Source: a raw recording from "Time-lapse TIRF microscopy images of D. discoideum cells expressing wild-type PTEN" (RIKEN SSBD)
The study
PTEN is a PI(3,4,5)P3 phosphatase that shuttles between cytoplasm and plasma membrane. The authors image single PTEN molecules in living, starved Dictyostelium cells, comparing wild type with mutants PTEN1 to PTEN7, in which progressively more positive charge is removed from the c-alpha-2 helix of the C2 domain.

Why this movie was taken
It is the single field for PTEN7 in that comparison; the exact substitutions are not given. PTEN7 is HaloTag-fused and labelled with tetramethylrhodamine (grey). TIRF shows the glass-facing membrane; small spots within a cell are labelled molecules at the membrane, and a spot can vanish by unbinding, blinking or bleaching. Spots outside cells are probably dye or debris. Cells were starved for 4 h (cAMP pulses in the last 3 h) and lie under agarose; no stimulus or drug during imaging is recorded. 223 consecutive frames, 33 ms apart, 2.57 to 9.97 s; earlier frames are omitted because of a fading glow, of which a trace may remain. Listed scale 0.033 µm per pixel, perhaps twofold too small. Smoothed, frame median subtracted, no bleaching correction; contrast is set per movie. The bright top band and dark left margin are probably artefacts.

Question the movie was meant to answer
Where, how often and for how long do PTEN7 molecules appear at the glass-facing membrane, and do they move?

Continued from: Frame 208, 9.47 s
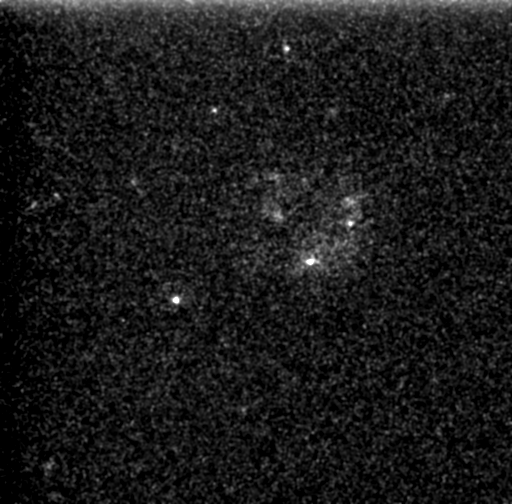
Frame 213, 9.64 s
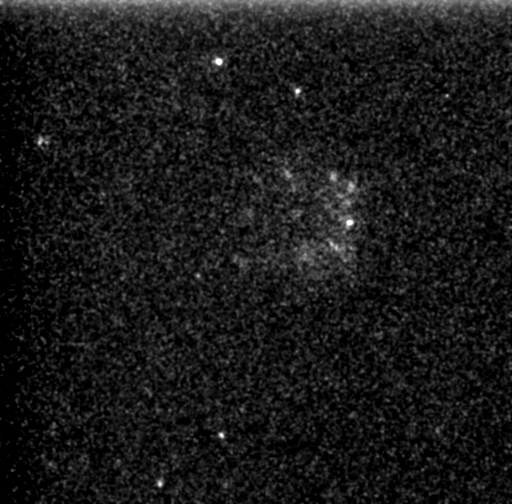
PTEN7 loses both of its resolved footholds, and weak binding reappears elsewhere. The bright lower-haze molecule stays in place through 9.54 s, is a broader, dimmer patch there at 9.57 s and has merged into haze by 9.60 s, a bright visit of about 0.1 s. Its softening before loss suits a bound molecule that loosens and diffuses away, but stuck dye going dark over the haze would look similar. A spot between it and the persistent one appears only at 9.54 s.

On the side opposite the denser haze, the soft patch becomes two lobes, then one compact spot at 9.54 s, and only faint traces remain at 9.57 s. Return to that area therefore looks temporary, not a lasting binding site.

By 9.64 s several soft spots line the margin near the persistent spot, which outlasts them all. They are probably brief PTEN7 arrivals or slowing molecules, though bright newcomers outside the cell keep dye possible.

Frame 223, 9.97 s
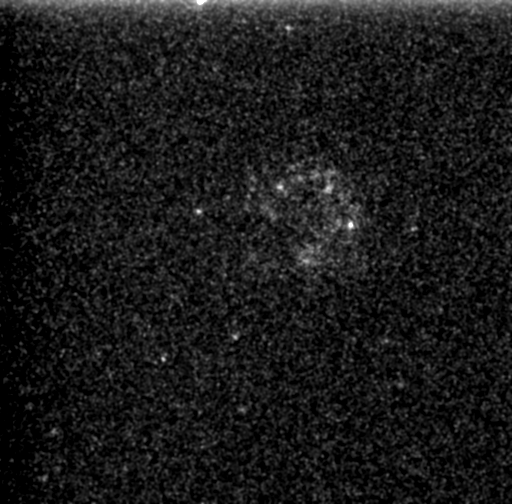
PTEN7 ends the movie as it began: sampling the membrane briefly, with no lasting bound pool. Two compact molecules appear at 9.70 s on the rim opposite the lower haze and toward the persistent spot. The first is a lobed patch at 9.74 s and paired spots nearby at 9.80 s, and both sites dissolve into hazy arcs by 9.87 s, as mobile, weakly held molecules would. Two other visits at the margin, at 9.74 and 9.87 s, each lasted under about 0.1 s. By 9.97 s, spots and arcs line the upper and denser sides, while the centre and the opposite side are equally dim.

The lower-haze patch recurs at nearly one site from 9.74 to 9.97 s, more consistent with closer membrane contact or local rebinding than with one stuck molecule.

The persistent spot shifts by less than 0.1 µm here but ends about 0.2 µm from its place at 2.57 s, having wandered up to 0.3 µm while spots on the glass stayed put (perhaps twice these distances). It is therefore not dye fixed to the glass, and its slow creep is quite unlike the steps of 0.2–0.3 µm per exposure seen in the brief visits. Overall, PTEN7 still binds and probably sometimes moves while bound, but blinking and stray dye prevent a true dwell time.

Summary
PTEN limits PI(3,4,5)P3 by binding the plasma membrane's inner face only transiently. PTEN7, which has lost the most positive charge from its cα2 helix in this series, still appears to reach the glass-facing membrane of this cell, but never visibly builds up there: the footprint's total signal stays within a few per cent from start to end. From 2.57 to 9.97 s, diffuse signal, probably mobile or loosely held PTEN7, keeps to one footprint while its texture reshuffles. Compact spots emerge from it and are lost, usually within 0.03–0.3 s. Bursts of several spots (3.47, 4.47, 7.00 s) largely fade within about 0.2 s, and the denser haze at 6.60 s thins by 6.70 s. Some molecules probably move while bound (4.17–4.27, 5.37–5.47, 7.10–7.17 s), whereas others hold their place (3.64–3.70, 4.64–4.94, 8.30–8.40 s). The haze is about twice as strong on one side of the footprint in every frame, yet bright resolved visits are about equally frequent on both sides, so this lasting asymmetry may reflect closer contact or more mobile PTEN7 rather than more stable binding. No cell migration is evident.

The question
Largely answered for this cell. Where: candidate PTEN7 molecules appear across the footprint, roughly 7–12 times more densely than spots on the surrounding glass, so stray dye accounts for only a minority. How often: irregularly, from almost none to about seven resolved spots in a frame (4.47 s), with about one bright spot per frame on average; no true rate can be given because labelling density is unknown. How long: about 70% of bright visits fill a single 0.03 s frame, about 10% last 0.13 s or more, and the longest lasts about 0.33 s (4.64–4.94 s). By the same criterion, about a third of visits in the wild-type movie last 0.13 s or more and about a fifth last 0.33 s or more. Visits of PTEN7 are thus much shorter, as expected if the helix's charge stabilises binding, though this compares one cell of each with unknown labelling, and blinking, fast motion and imperfect linking prevent a true dwell time. Bleaching is unlikely to dominate if it is as slow as in fixed cells, about 0.1 per second [PMC3542079]. Movement: probable for some, with steps up to 0.2–0.3 µm per frame, possibly twice that, though successive arrivals could mimic it. The spots at 8.00–8.17 s are interrupted and do not make a track.

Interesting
1. The persistent spot beside the haze is not fixed to the glass. It shifts about 0.17 µm from 2.57 to 3.70 s while two spots outside the cell stay still, and about 0.3 µm by 6.70 s (perhaps twice that), then partly returns, without ever going dark. Its slow wander, about 0.003–0.01 µm²/s, approaches that reported for stably bound PTEN, 0.01–0.03 µm²/s [PMC6203803]. It could be one rare stable PTEN7, a cluster, a vesicle or an autofluorescent granule moving with the cell. High confidence in the movement, low in identity. Test: image unlabelled cells, count bleaching steps and add a vesicle marker.

2. The haze forms a crescent rather than a ring: on average the centre is no dimmer than the side opposite the dense haze, so apparent rings (7.07–7.14 s) are passing arrangements. High confidence in the lasting asymmetry, low in its cause. Test: combine a uniform membrane marker with interference reflection imaging.

3. Signal returns to small areas: in the lower haze (9.07–9.97 s), between it and the persistent spot (8.27–8.87 s) and opposite the denser haze (8.30–9.10 s), hinting at local rebinding, confinement or blinking. At 8.87 s two molecules are resolved at the last site, so not all of this is one emitter. Low confidence in the cause. Test: compare recurrence with randomised positions, using sparse, photostable labelling and a lipid sensor.

